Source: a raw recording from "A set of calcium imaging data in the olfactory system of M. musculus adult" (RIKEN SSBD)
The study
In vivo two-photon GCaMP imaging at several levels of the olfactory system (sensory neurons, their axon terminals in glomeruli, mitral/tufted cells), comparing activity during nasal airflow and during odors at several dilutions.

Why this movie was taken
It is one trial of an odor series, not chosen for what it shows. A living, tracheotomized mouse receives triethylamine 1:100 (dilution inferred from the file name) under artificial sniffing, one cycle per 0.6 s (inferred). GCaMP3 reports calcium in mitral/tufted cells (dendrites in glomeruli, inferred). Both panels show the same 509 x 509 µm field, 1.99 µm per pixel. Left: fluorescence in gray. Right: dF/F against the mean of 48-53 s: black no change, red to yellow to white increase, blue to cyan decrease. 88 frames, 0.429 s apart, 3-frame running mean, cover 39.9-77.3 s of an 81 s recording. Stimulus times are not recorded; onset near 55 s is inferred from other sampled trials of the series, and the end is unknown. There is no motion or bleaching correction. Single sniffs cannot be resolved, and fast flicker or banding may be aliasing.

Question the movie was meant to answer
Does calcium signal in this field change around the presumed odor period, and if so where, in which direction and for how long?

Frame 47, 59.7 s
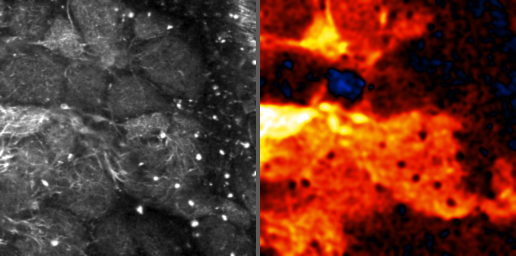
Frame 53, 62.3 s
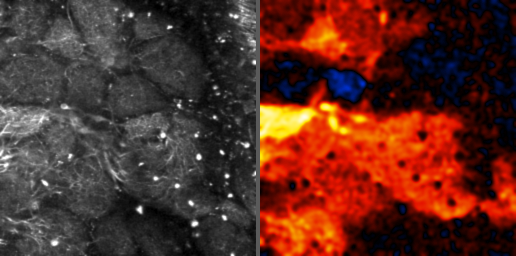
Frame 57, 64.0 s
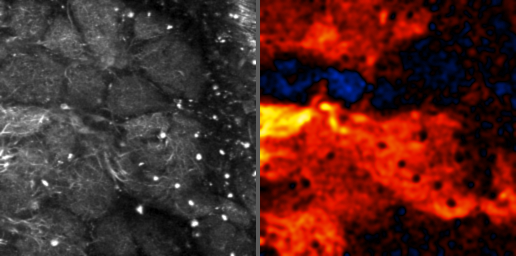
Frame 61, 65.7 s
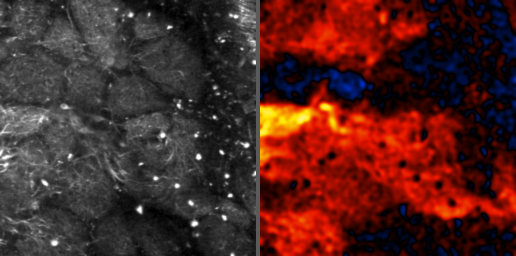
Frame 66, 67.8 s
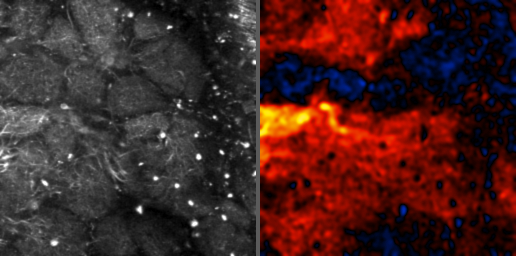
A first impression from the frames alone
A briefly excited glomerulus turns suppressed, and is most suppressed after the active tufts fall silent. Seen: this glomerulus rises moderately at 56.2-56.7 s, is back near reference by 58.0 s, and is coherently below it from about 58.8 s, within sharp borders. The drop roughly doubles as excitation collapses (68.3 s), reaches about 17% at 69.1-69.6 s and loosens by about 73 s. Known: interneurons can link glomeruli, and loss of sensory glutamate can also lower mitral/tufted calcium. Inference: inhibition driven only by the active tufts should ease when they stop. The timing therefore suggests lagging inhibition, a post-odor fall in airflow-driven input, or unmasking as scattered light from active tufts disappears. The second trial is reported to repeat the late deepening.

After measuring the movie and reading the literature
Late dip is mostly a mask lifting
One glomerulus in the mouse olfactory bulb is quietened within about two seconds of the odor response and stays quiet for several seconds after most neighbours stop, but in both trials examined most of its apparent extra plunge at that moment looks like diffuse glow from active neighbours disappearing.

The deciding tests, a clean-air valve switch, airflow timing and imaging of sensory input, cannot be run here. The evidence is one glomerulus in two trials of one field.

That glomerulus brightens briefly when the triethylamine response begins, falls below rest and appears to plunge when most active glomeruli go quiet. The raw pixels confirm this in 2 of 2 trials: in the first, near -10% in the display at 64.8 s, -18% at 69.1 s and recovered by 74.3 s. Motion and saturation are negligible.

Most of the plunge does not belong to this glomerulus. The dim gaps beside it fall by almost as many gray units, with half-drop times within 0.1 s of it. The step map is a wash that ignores its borders, whereas the signal below rest outlines it sharply. Minus the gaps, suppression is strong by 58-59 s and changes little at the collapse: -4.3 to -4.7 units and -3.7 to -3.9. A planar surround gives -0.12 and +0.41, within sham range.

That assumes gap light adds fully inside the glomerulus. Inferring the weight from the fine pattern of suppression gave 0.92-1.25 in trial 7 but 0.60-0.72 in trial 9, with wide intervals. So trial 9 may keep a third to a half of its deepening. Its pattern strength also rises, 0.37 to 0.51, while trial 7's falls, 0.73 to 0.58; growth like the raw mean would have reached about 1.4 in both. A brief dip in trial 7 survives correction, a flexible quadratic surround keeps a step in both trials, and the haze is uneven across the field. A partial real deepening is therefore not excluded.

The best account, about 80% likely, is sustained suppression under diffuse fluorescence that lifts at the collapse, which explains the larger part of the plunge. Whether that light is out of focus or from real crossing dendrites is untested. The 3-frame averaging, uncorrected background and fractional display could together produce the misleading trough in dF/F; they could not produce the sharply bounded suppression.

What remains is a suppression that outlasts the main collapse by about 5 s in trial 7 and 7-8 s in trial 9. Some upper glomeruli, including those directly above it, stay excited until about 72 s in trial 7, so it need not outlive every driver. Its cause is unknown.

Suppressed mitral/tufted glomeruli are published (PMC8059884; PMC11908152), as is diffuse dendritic signal in wide-field imaging (PMC5517565). The source paper was not accessible.

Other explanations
1. Real post-odor deepening (lagging inhibition or rebound) as the main part: about 15%; as a minor part in at least one trial: about 35%. FOR: trial 9 texture and gap weight; residual dip in trial 7. AGAINST: no G-shaped step beyond sham positions in either trial; gaps drop simultaneously; texture far short of the growth expected.
2. Fall in airflow-driven input after the odor: about 10% as a contributor. FOR: neighbours sit slightly below reference in trial 7 (Right -10%, Left -9%). AGAINST: in trial 9 they are +5% and +3% at G's trough, 69.1 s. No airflow trace, so not testable.
3. Motion, focus or bleaching: under 3%; shifts at most 0.25 px and the signal recovers.
4. All suppression is a background artefact: under 3%; correction enlarges it.

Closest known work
Nearest opened: PMC8059884, dual glutamate and calcium imaging of mouse mitral/tufted glomeruli. Same: suppressive responses exist, usually with a fall in glutamate. Differs: shorter pulses; suppression scored only to 0.5 s after offset. Left as new here: only a single-glomerulus example of suppression lasting seconds past the collapse, without mechanism.
PMC11908152 (opened): two-photon mitral/tufted glomeruli, awake mice. Same: excited and suppressed glomeruli in one field. Differs: concentration study; late unmasking not seen in the passages read.
PMC5517565 (opened): out-of-focus mitral/tufted lateral dendrites add a diffuse, non-glomerular signal. Same kind of contamination, but wide-field imaging.
PMC3610170 (opened): sniff changes, including at odor offset, alter GCaMP2 mitral/tufted signals; no late deepening in the passages read.
PMC5719977 (search abstract only): mitral cells adapt to continuous odor.

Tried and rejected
Uncorrected ROI trace as evidence of deepening: rejected because the gaps share the step. Quadratic surround: rejected as ill-conditioned, although it favours deepening. Scaling scatter from the distant active tuft: not used, because haze is not uniform. Distant neighbours as haze control: insufficient, since their steps differ and they have their own responses. Lower-centre glomerulus that also dips after collapse: mostly shared with its border, so not an independent case. Colour-panel percentages depend on my assumed decoding.

